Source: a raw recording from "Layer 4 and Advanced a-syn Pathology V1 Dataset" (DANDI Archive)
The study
Alpha-synuclein preformed fibrils (PFFs), which seed Lewy-like aggregates, were injected into mouse primary visual cortex (V1), and neuronal calcium was imaged there in vivo: in layer 4 at 3-6 months after injection, and in other mice at an advanced stage.

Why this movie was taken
It is one of many recordings made to follow V1 activity, not chosen for what it shows. Live Scnn1a-Cre:GCaMP8s mouse 1461, 3 months after injection; the file does not say whether it received fibrils or was a control. Two-photon imaging of GCaMP8s, targeted mainly to layer 4 excitatory neurons; it brightens when they fire and does not label aggregates. The run is labelled DG, read as drifting gratings; stimulus times are not stored. Left: fluorescence, fixed contrast. Right: same field, dF/F against each pixel's 30th percentile in this clip, black 0% to white +76%; fine speckle is noise, embossed edges are tissue motion. Raw rate 10 Hz; raw frames 857-1456 of 1500, four averaged per frame (0.4 s), 150 frames, 0-59.6 s. Averaging hides faster events. Frames were rigidly aligned, smoothed and downsized; bleaching was not corrected. Spatial scale is not recorded; the view may be rotated or mirrored.

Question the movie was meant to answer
Which labelled V1 cells change in calcium signal during a visual stimulation run, when, and how are these changes distributed across cells and time?

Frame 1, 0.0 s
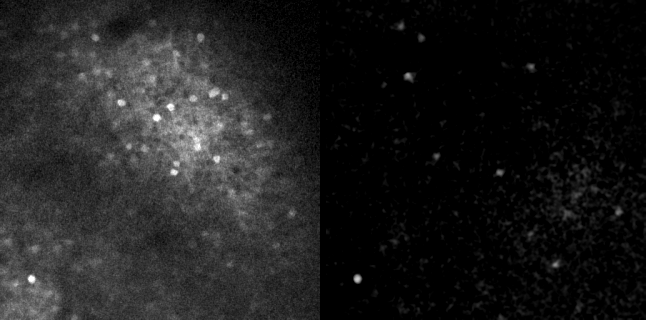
The labelled cells are mainly layer 4 excitatory neurons of mouse V1, which receive strong visual input from the thalamus and pass it to other cortical layers. When one fires, calcium enters through voltage-gated channels and GCaMP8s brightens, then fades as calcium is cleared. In other studies, drifting gratings drive such neurons selectively by orientation, direction and spatial position, so different subsets should respond to different stimuli. The wider study asks whether seeded alpha-synuclein pathology alters this activity, but this mouse's treatment is unknown and aggregates are not labelled.

At this moment activity is sparse. Only about ten compact, soma-sized spots stand above their own baseline, scattered across the field; the strongest is an isolated cell in the smaller labelled patch, bright in both views. Several of the brightest somata in the main patch show almost no dF/F, so they are near their usual level, probably through high indicator expression or sustained calcium. The haze around the somata is probably neuropil, mixed with out-of-focus fluorescence, and it shows no clear patch-wide rise. With no stimulus times, these cells could be responding to a grating, decaying from an earlier response, or firing spontaneously.

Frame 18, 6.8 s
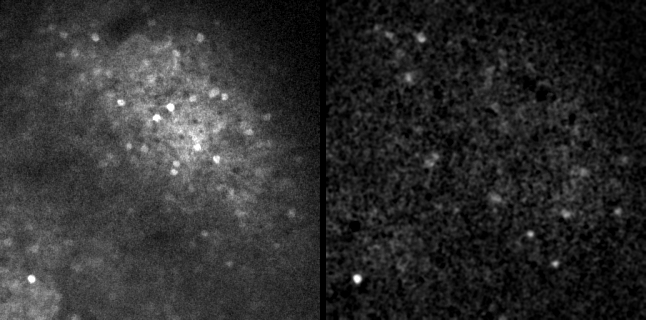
Layer 4 activity combines brief rises in individual cells with a swing shared by the whole tissue. At 2.0 s one of the brightest central somata jumps above baseline; it weakens by 2.8 s and is back by 4.8 s. A nearby soma peaks at 3.2 s and is faint by 4.0 s, and two somata near the top of the patch, already modestly active, also peak at 3.2 s. These short, unequal rises fit spike bursts followed by calcium clearance, perhaps driven by different grating phases or directions, though spontaneous firing is equally possible. The central soma's rise shows that its high resting fluorescence did not prevent it from reporting activity.

The isolated cell in the smaller patch stays strongly elevated throughout, probably through repeated firing, though sustained calcium is possible.

Diffuse signal rises across the field at 2.0–2.8 s, falls by 4.0 s and returns by 6.8 s. It changes by a similar fraction in well and poorly labelled tissue with almost no displacement, so shared neuropil activity, much of it out of focus, is the likelier source. Somata that stay dark at 6.8 s are probably cells that do not join this rise.

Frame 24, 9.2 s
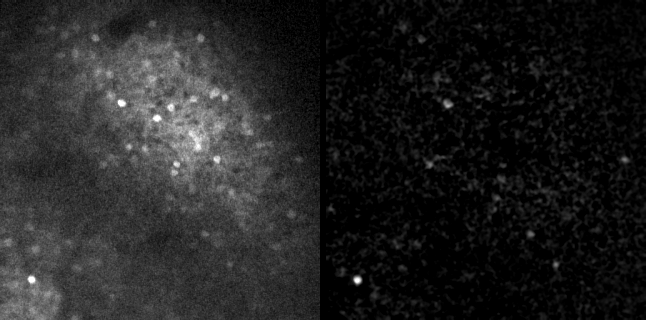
Activity passes from one small group of layer 4 cells to another. A soma on the flank of the main patch, near baseline at 7.2 s, starts to brighten at 7.6 s, is strong at 8.0–8.4 s and is still fading at 9.2 s. This quick rise and slower fall fits a spike burst followed by calcium clearance, perhaps with some continued firing. Meanwhile, a soma near the top of the patch fades sharply between 7.6 and 8.0 s, and an adjacent active pair declines more gradually. A changing grating could recruit cells this way, but so could independent spontaneous firing.

Diffuse signal drops across the field between 7.2 and 8.0 s, ending its second swing. Sharp structure keeps its place, so shared neuropil input has probably subsided, although a small focus change cannot be excluded. The flank soma's rise runs against this drop, which favours real firing in that cell. The isolated cell stays high, still suggesting repeated firing or sustained calcium.

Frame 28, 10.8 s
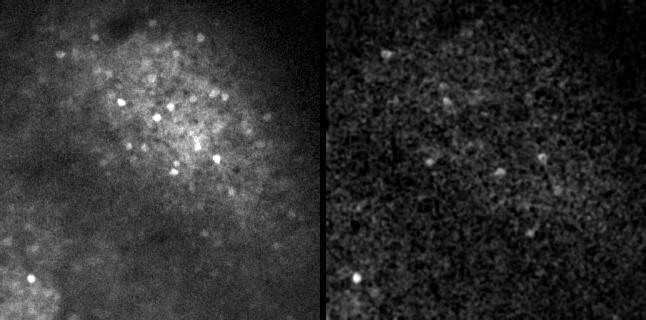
The flank neuron fires again, and other layer 4 cells then join. The soma that burst at 8.0 s, one of the brightest in the main patch, is still modestly elevated at 9.2–9.6 s. It jumps at 10.0 s, stays high at 10.4 s and is weaker at 10.8 s. This renewed rise from a partly elevated level suggests a second spike burst about two seconds after the first. At 10.8 s, two somata toward the lower side of the patch stand out, and one on its outer edge, faintly rising since 10.0 s, becomes clear. Their near-coincidence could reflect a shared grating preference or chance.

Diffuse signal climbs again by 10.8 s, even in weakly labelled tissue. This is its third rise, after those near 2.4 and 7 s, so the swings return about every four seconds. Such regularity fits neuropil driven by a repeating stimulus better than irregular movement, though slight displacement may give some spots their crescent shape. The lower-side cells exceed the haze, favouring real firing, but one frame cannot settle it. The isolated cell remains high.

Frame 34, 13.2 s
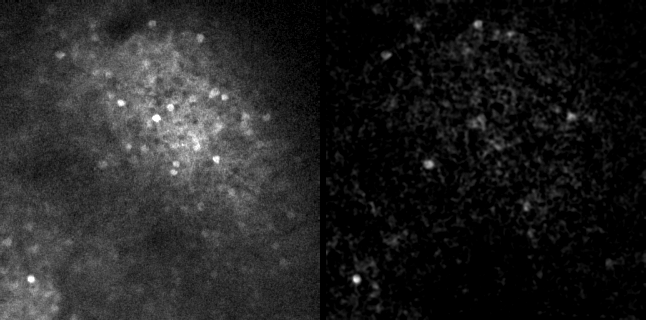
Layer 4 activity again shifts between small groups, and the cells prominent at 10.8 s part ways. One lower-side soma peaks at 11.2 s and fades from 11.6 s, which supports a real spike burst. Its partner falls by more than half at 11.2 s and is near baseline at 11.6 s, so the earlier suggestion that the two share a grating preference weakens; the partner either fired only briefly or shifted slightly. The outer-edge soma, on the far flank, fades by 11.6 s and rises again at 12.8 s.

A soma on the side facing the smaller patch, weak at 11.6 s, becomes strong by 12.4 s and stays high through 13.2 s, probably through continued firing. Signal around the brightest central soma rises at 12.0–12.8 s and then weakens; its split shape could mean two active neighbours or a shifted bright cell. Two more somata, at the top and on the opposite, upper flank, emerge by 12.8–13.2 s.

The diffuse rise at 12.0 s is strongest in the main labelled patch and weak elsewhere, which favours local neuropil activity over a field-wide focus change. The isolated cell stays high.

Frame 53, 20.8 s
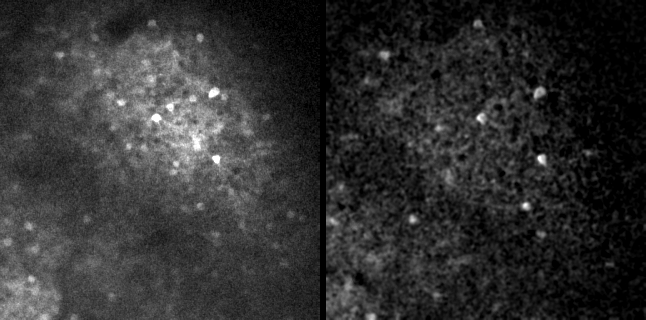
Layer 4 activity quiets and then re-forms in a partly familiar group of cells. A lower-edge soma first fires alone, climbing from 13.2 s, peaking near 15.2 s and almost gone by 16.0 s. The isolated cell in the smaller patch finally falls, weakening from 14.4 s to near its dF/F baseline by 17.6–18.4 s while its raw fluorescence keeps sinking. At 20.8 s it stays low while the tissue around it rises, so its long elevation was not a fixed property of the cell. A fall over several seconds is slow for GCaMP8s after firing stops, so its spiking probably tapered off, though slow calcium clearance or drift could contribute. The soma facing the smaller patch also fades, gone by 16.8 s.

At 16.8 s almost no cell exceeds baseline, and the diffuse signal dips by a similar fraction in well and poorly labelled tissue, as expected if shared neuropil drive is weak.

By 19.6 s an upper-flank soma and one between the patches rise, joined at 20.8 s by the brightest central soma and a bright lower-flank one. The top and far-flank somata and the lower-edge soma also return, perhaps because a stimulus recurred. The diffuse signal rises everywhere as well, but these somata exceed it while others stay dark, favouring selective firing.

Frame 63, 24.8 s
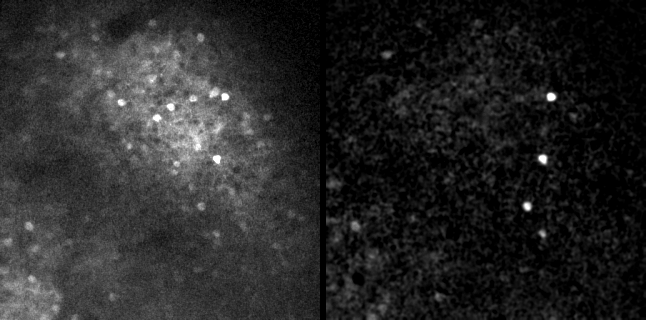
Layer 4 activity narrows to a few strongly active neurons, and some now sustain their signal rather than giving brief bursts. The lower-flank soma strengthens by 21.2 s and stays high through 24.8 s. GCaMP8s usually decays faster than this, so repeated firing probably keeps calcium up, although the display ceiling hides any modulation. The lower-edge soma dips at 21.6 s and then recovers, and a soma just beyond it peaks near 22.8 s and fades. Their overlapping but unequal time courses fit a shared stimulus acting on differently tuned cells, or independent firing.

The rest of the group seen at 20.8 s drops back: the central soma is weaker by 21.6 s, the upper-flank soma by 22.0 s, and the far-flank soma only by 24.8 s. Beside the upper-flank soma, a separate neighbour rises abruptly between 24.0 and 24.8 s, so nearby cells can fire at different times. Diffuse signal peaked earlier, near 23.2 s, and is no higher at 24.8 s than at 24.0 s, so a general brightening cannot explain this rise.

The isolated cell keeps sinking in raw fluorescence and by 24.4 s shows as a dark disc, below its own dF/F baseline. That baseline must therefore include raised calcium.

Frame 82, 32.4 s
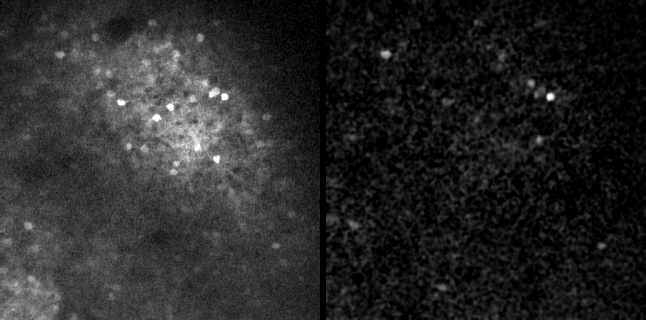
Layer 4 activity peaks briefly, then most of the sustained group falls silent. At 26.0 s the brightest central soma and another in its flanking tissue rise, the far-flank soma strengthens, and thin processes appear beside several active cells. These are probably dendrites filling with calcium as spikes spread back from the soma, although the lower-flank soma was already bright without its apparent process, so a slight focus shift may have revealed it. The central response is weak by 27.2 s and nearly gone by 27.6 s.

The lower-flank and lower-edge somata fade over 27.2–30.0 s, ending their long elevation, probably as firing stops and calcium clears. Diffuse signal falls field-wide from 26.8 to 28.0 s and is lowest at 28.4–29.2 s, about four seconds after its previous dip, which continues the regular swing and fits a pause in stimulus-driven neuropil input.

The upper-flank neighbour dips to about a quarter of its peak dF/F at 28.0 s and is strong again by 29.6–32.4 s, consistent with renewed firing. The far-flank soma also returns by 32.4 s, perhaps through a repeated stimulus, while the isolated cell reaches its lowest level near 28–30 s.

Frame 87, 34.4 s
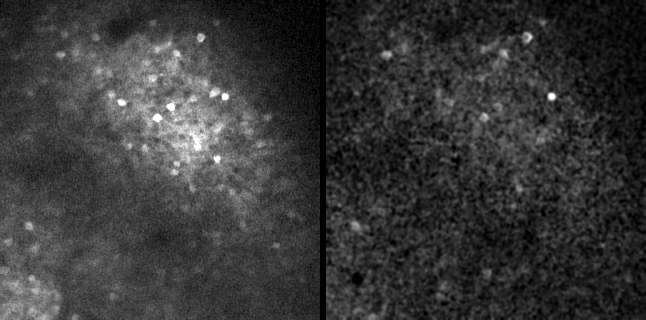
Layer 4 activity shifts toward the top of the main patch while one neuron keeps firing strongly. The upper-flank neighbour stays near the display ceiling throughout, probably through repeated spiking that keeps calcium high, whereas the far-flank soma fades until 34.0 s. An inner soma near the top rises from 33.2 s, and the top soma follows, becoming clear at 34.0 s and strong by 34.4 s. This staggered recruitment fits cells tuned to different grating phases or directions, or independent firing. The top soma's ring shape fits GCaMP in cytoplasm around a dark nucleus.

Two bright central somata gain similar thin rims at 34.0 s, well above the haze around them. They probably fire modestly as the diffuse signal begins another of its regular field-wide rises, so the same stimulus may drive both, though a small focus change could add to the rims.

At 34.4 s the isolated cell is again a dark, soma-sized disc against its brightening surroundings in the smaller patch. Lying below its own 30th-percentile baseline, it is quieter than usual, so dF/F understates its earlier activity.

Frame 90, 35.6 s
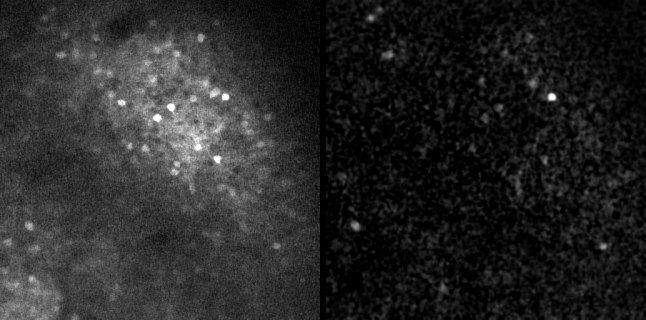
Layer 4 activity moves from the top of the main patch to scattered outlying neurons. The top soma dims from 34.8 s and is weak by 35.6 s, and the inner soma near it also fades, as expected when short bursts end and calcium is cleared. The far-flank soma brightens again at 34.8 s, then weakens. Two outlying cells, one beyond the far flank and one isolated on the opposite side of the field, emerge at 35.2 s and persist at 35.6 s while diffuse signal collapses, which favours real firing. A soma above the smaller patch stays elevated, and the upper-flank neighbour remains near the display ceiling, probably through continued spiking.

The two central somata form clearer rims at 34.8 s, when the diffuse signal peaks, then fade with it but keep a residue at 35.6 s. A common, stimulus-paced drive to these cells and to the neuropil would explain this, because the diffuse swing has kept its four-second spacing. The isolated cell's dark disc vanishes only as its surroundings also reach the display floor, so this does not show recovery.

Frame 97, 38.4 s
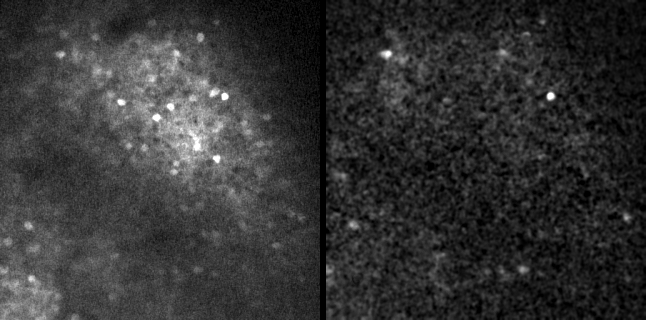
Layer 4 activity returns to neurons used earlier, with a fresh burst in the far-flank soma. This cell is nearly at baseline by 36.8–37.2 s, reappears at 37.6 s while most of the field is still dark, and is strong at 38.0–38.4 s, which favours renewed spiking over a focus shift. Its repeated rises could reflect a recurring stimulus or spontaneous bursting. The tissue around it also brightens, probably through active neuropil, as the diffuse signal makes its next field-wide rise.

The inner soma near the top rises a little at 36.0–36.4 s, dips by 37.2 s, then peaks at 38.0 s and weakens by 38.4 s. The upper-flank soma brightens briefly at 36.8–37.2 s, against a field-wide drop, and is faint by 38.0 s, while its neighbour stays at or near the display ceiling.

Of the two outlying cells, the one beyond the far flank fades first and the opposite one is weak by 37.6 s. Two other outlying somata stand out at 38.4 s, but with the haze rising, their firing is less certain.

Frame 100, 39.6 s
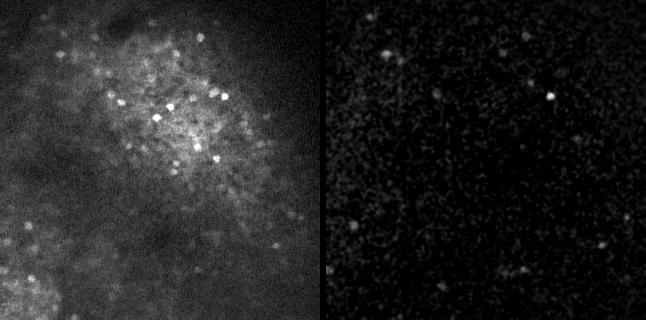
Layer 4 activity moves on again as the far-flank soma's burst winds down and weaker responses appear elsewhere. That soma fades steadily from 38.4 s but is still elevated at 39.6 s, fitting calcium clearance after spiking, perhaps with some continued firing. A smaller spot beside it, with a thin line trailing away at 39.2 s, could be an active dendrite or a second cell.

The top soma regains its ring by 39.2 s and dims by 39.6 s, while the inner soma near it stays modestly raised. The upper-flank neighbour remains very bright, probably through repeated spiking.

Diffuse signal collapses across the field at 39.6 s, on schedule for its four-second swing, so shared neuropil drive has probably paused. Yet a soma at the main patch's inner flank emerges then, as does one beyond the far flank, favouring real firing. One of the two outlying somata from 38.4 s stays bright at 38.8 s before fading, which strengthens the case that it fired; another outlying cell rises at 39.2 s. These staggered onsets suggest different tuning or independent firing.

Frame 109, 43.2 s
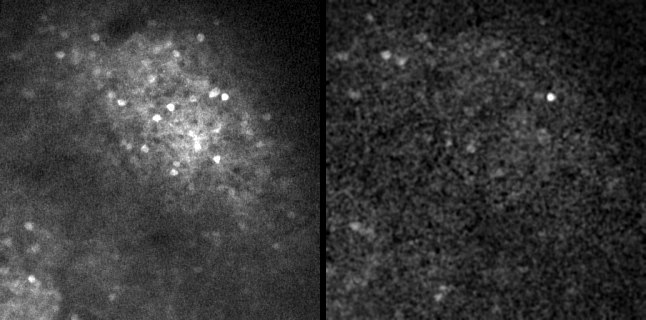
Layer 4 activity passes from the inner flank of the main patch to its top, then to the side facing the smaller patch. The inner-flank soma that emerged at 39.6 s is brighter at 40.0 s, when the rest of the field is darkest, then weakens by 40.8 s; this strengthens the case for a brief burst. The inner soma near the top, almost at baseline at 40.0 s, is strong by 40.8 s and fades through 42.4 s, a fast rise and slow fall that fits fresh spiking followed by calcium clearance.

By 41.6 s a compact soma facing the smaller patch becomes active. It outlasts a drop in the diffuse signal at 42.0 s but is weak by 43.2 s, when a nearby soma is modestly raised. Such succession fits differently tuned cells or independent firing.

The upper-flank neighbour dips slightly at 40.0 s and then returns to the display ceiling, probably through continued spiking. The far-flank soma brightens again by 43.2 s, but the diffuse signal also rises, so renewed firing is uncertain.

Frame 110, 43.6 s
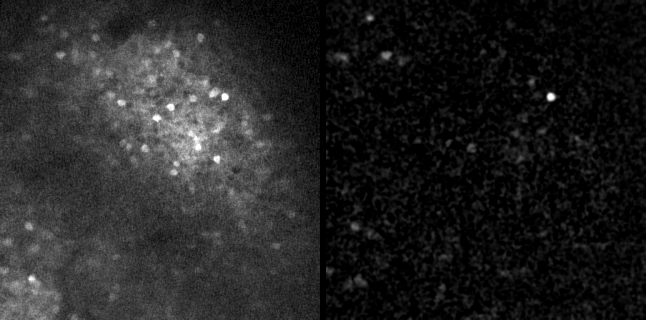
Layer 4 activity now stands out as a few separate firing neurons, because the shared diffuse signal collapses by roughly a tenth within one 0.4 s step. The loss is of similar fraction in well and poorly labelled tissue and falls at the usual point of the four-second swing, so it probably marks falling neuropil drive, and it need not mean that individual neurons fell silent.

The far-flank soma stays clearly elevated through the drop, which favours real firing in its 43.2 s rise, left uncertain earlier. The smaller spot beside it fades more, so it may be a separate cell or a process with its own time course. Two outlying cells beyond that flank strengthen against the drop, probably through new spiking, though one frame cannot settle it.

The upper-flank neighbour remains at the display ceiling, consistent with continued firing, and the soma facing the smaller patch keeps only a weak residue. A faint, irregular rise covers the isolated cell in the smaller patch and a spot touching it. The cell's raw fluorescence has been climbing slowly since about 38 s, so early renewed activity is more likely than tissue displacement.

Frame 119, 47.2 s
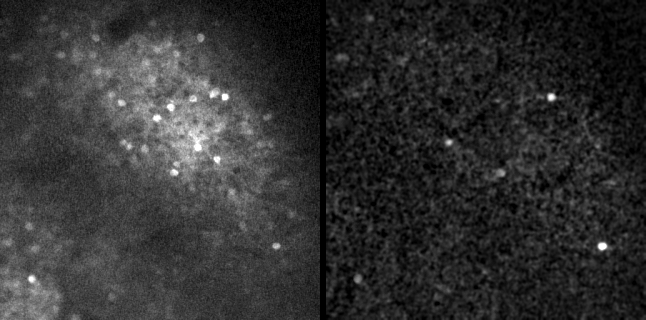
A layer 4 neuron facing the smaller patch fires again, and a distant one then bursts. The facing soma that was active around 41.6–43.2 s fades to a weak residue by 43.6–44.4 s. It stands out again at 44.8 s, when the field is darkest, and is strong by 45.6–46.0 s and fading by 47.2 s, which favours a second spike burst followed by calcium clearance. The soma beside it, modestly raised at 43.2 s, fades by 44.0 s and stays quiet, so the two are not locked together. An outlying neuron, the one seen earlier on the opposite side of the field from the far flank, is faint at 46.4 s and reaches the display ceiling by 47.2 s, also brightening in raw fluorescence. A rise this large and compact probably reflects a strong new burst. Different tuning or independent firing could explain the sequence.

The far-flank soma dims through 44.8 s, ending its burst. The upper-flank neighbour dips with the field at 44.8 s, then recovers, so its firing probably continued. In the smaller patch, the isolated cell becomes a compact soma by 46.0 s, with a fainter spot beside it, which favours renewed firing. A lower-side soma also rises at 47.2 s, but so does the diffuse signal, so this is less certain.

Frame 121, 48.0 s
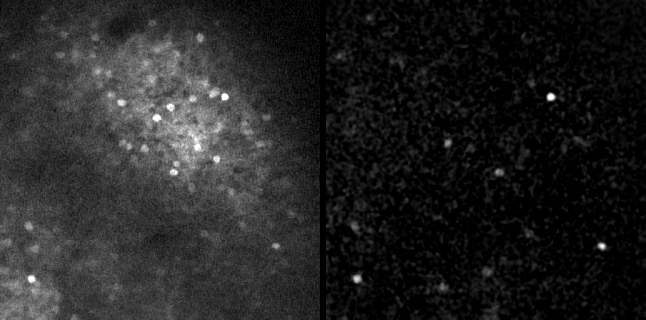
Layer 4 activity shifts toward the smaller patch as the outlying neuron's burst starts to wind down. The isolated cell in the smaller patch, modest at 47.2 s, is clearly stronger at 47.6 s and holds that level at 48.0 s, while diffuse signal falls across the field. A compact rise against that drop is hard to explain by general brightening, so its spiking has probably intensified.

The outlying neuron stays near the display ceiling at 47.6 s, then dims in both views by 48.0 s. This is probably early calcium clearance, since its fall is far larger than the field-wide drop. The cell facing the smaller patch continues its slower decay.

The lower-side soma weakens at 47.6 s but persists as a small disc at 48.0 s, which favours real, modest firing over the haze that made it uncertain earlier. The upper-flank neighbour stays at the ceiling. Faint spots in the tissue between the patches and above the smaller one, emerging from 47.6 s, may be weakly active cells.

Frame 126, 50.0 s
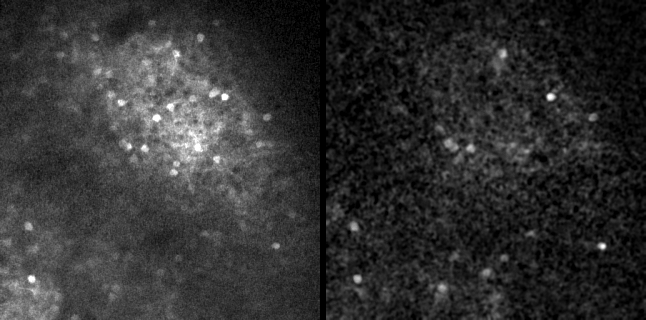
Layer 4 activity returns to the side of the main patch facing the smaller one, then spreads to its top. The facing cell, which had been decaying, dips at 48.4 s and strengthens through 49.6 s, so it probably fired again. The soma beside it emerges at 48.4 s and peaks at 49.2 s. Their different peaks fit unequal tuning or independent firing, and by 50.0 s the first cell's signal looks double, suggesting that an adjoining neuron has joined.

The inner soma near the top rises steadily from 49.2 s and also brightens in raw fluorescence by 50.0 s, favouring new spiking; the weak tail beside it could be a dendrite or a second cell. A soma on the outer flank appears at 49.2 s and persists.

The upper-flank neighbour dips briefly at 49.2 s, though the field is no darker than at 48.4 s, so its sustained firing may fluctuate, but movement remains possible. The isolated cell weakens slightly through 49.6 s, and the outlying neuron fades unevenly before strengthening at 50.0 s, when diffuse signal also rises.

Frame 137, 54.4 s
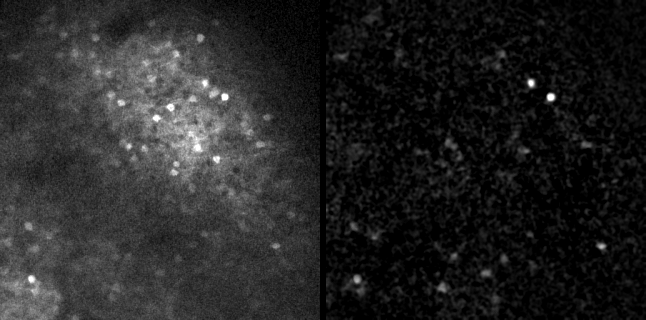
Layer 4 activity contracts to a few strong neurons, including a newly recruited soma beside the sustained upper-flank neighbour. The new cell is near baseline at 52.0 s, clear by 52.8 s and at the display ceiling by 53.2 s, and it also brightens in raw fluorescence. It remains strong at 54.4 s while diffuse signal falls, so a fresh spike burst is more likely than a focus shift. The neighbour was already at the ceiling, probably through continued spiking, so the two neurons do not share one time course. They could differ in tuning or fire independently.

The cells facing the smaller patch fade by 51.6 s, leaving only a weak residue, and the inner soma near the top also dims, as expected when bursts end and calcium is cleared. The outlying neuron stays bright through 51.6 s, then falls but remains elevated. The isolated cell strengthens again by 52.8 s and outlasts the 54.4 s drop, probably through renewed firing.

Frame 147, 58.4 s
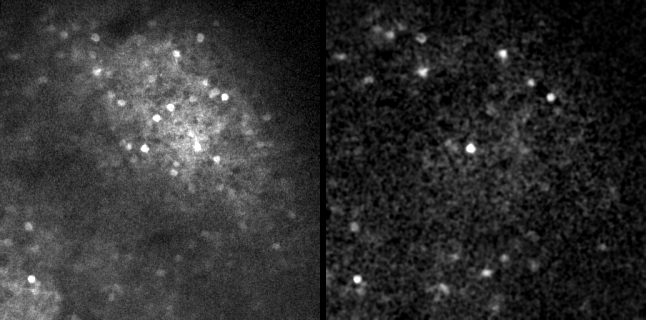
Layer 4 activity re-expands as new neurons join while the pair on the upper flank starts to wind down. The inner soma near the top climbs again over more than two seconds, standing out at 56.4 s when the field is darkest and becoming strong by 57.2 s. GCaMP8s can rise much faster than this, so calcium probably built up over repeated spikes.

By contrast, a soma facing the smaller patch is only a faint ring at 57.2 s, then reaches the display ceiling at 57.6 s and brightens in raw fluorescence, fitting an abrupt, strong burst. The cell beside it, briefly brighter at 55.2 and 57.2 s, does not follow. On the opposite flank, another soma is modest until 58.0 s and strong by 58.4 s. These staggered onsets fit different tuning or independent firing.

The recently recruited upper-flank cell declines gradually after about 56 s, and its long-active neighbour weakens slightly at 58.4 s, perhaps as firing slows. The outlying neuron falls to a weak residue, while the isolated cell in the smaller patch stays high, probably through continued firing.

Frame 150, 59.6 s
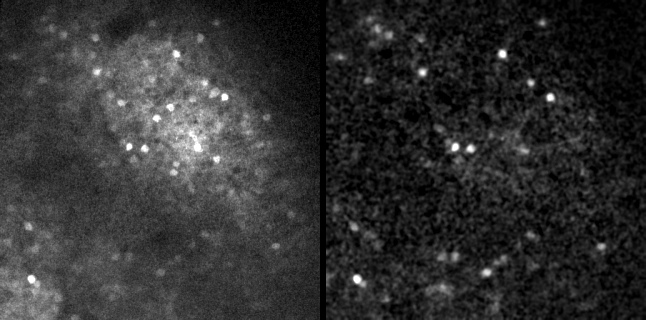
Layer 4 activity spreads to an immediate neighbour and becomes broader than at any earlier moment. The cell beside the recently bursting soma facing the smaller patch now fires strongly too. After a modest rise at 57.2 s it is a faint smudge through 58.8 s, then jumps to the display ceiling at 59.2 s, stays there at 59.6 s and brightens clearly in raw fluorescence. The diffuse signal rises only slightly, so a new spike burst is most likely. It joins about 1.6 s after its neighbour, which is starting to dim by 59.6 s, probably as calcium clears. The delay could reflect different tuning, independent firing or a direct connection, which this movie cannot test.

The long-active upper-flank neuron is again bright, so its dip at 58.4 s was brief, while its companion stays modestly elevated. The inner soma near the top and the isolated cell remain high, probably through continued spiking, and several outlying somata between and below the patches are also active. About 22 of the 76 most variable cells exceed their surroundings by more than a quarter of baseline, against about 14 or fewer through most of the clip. Activity thus ends strong in a few neurons but recruited across many.

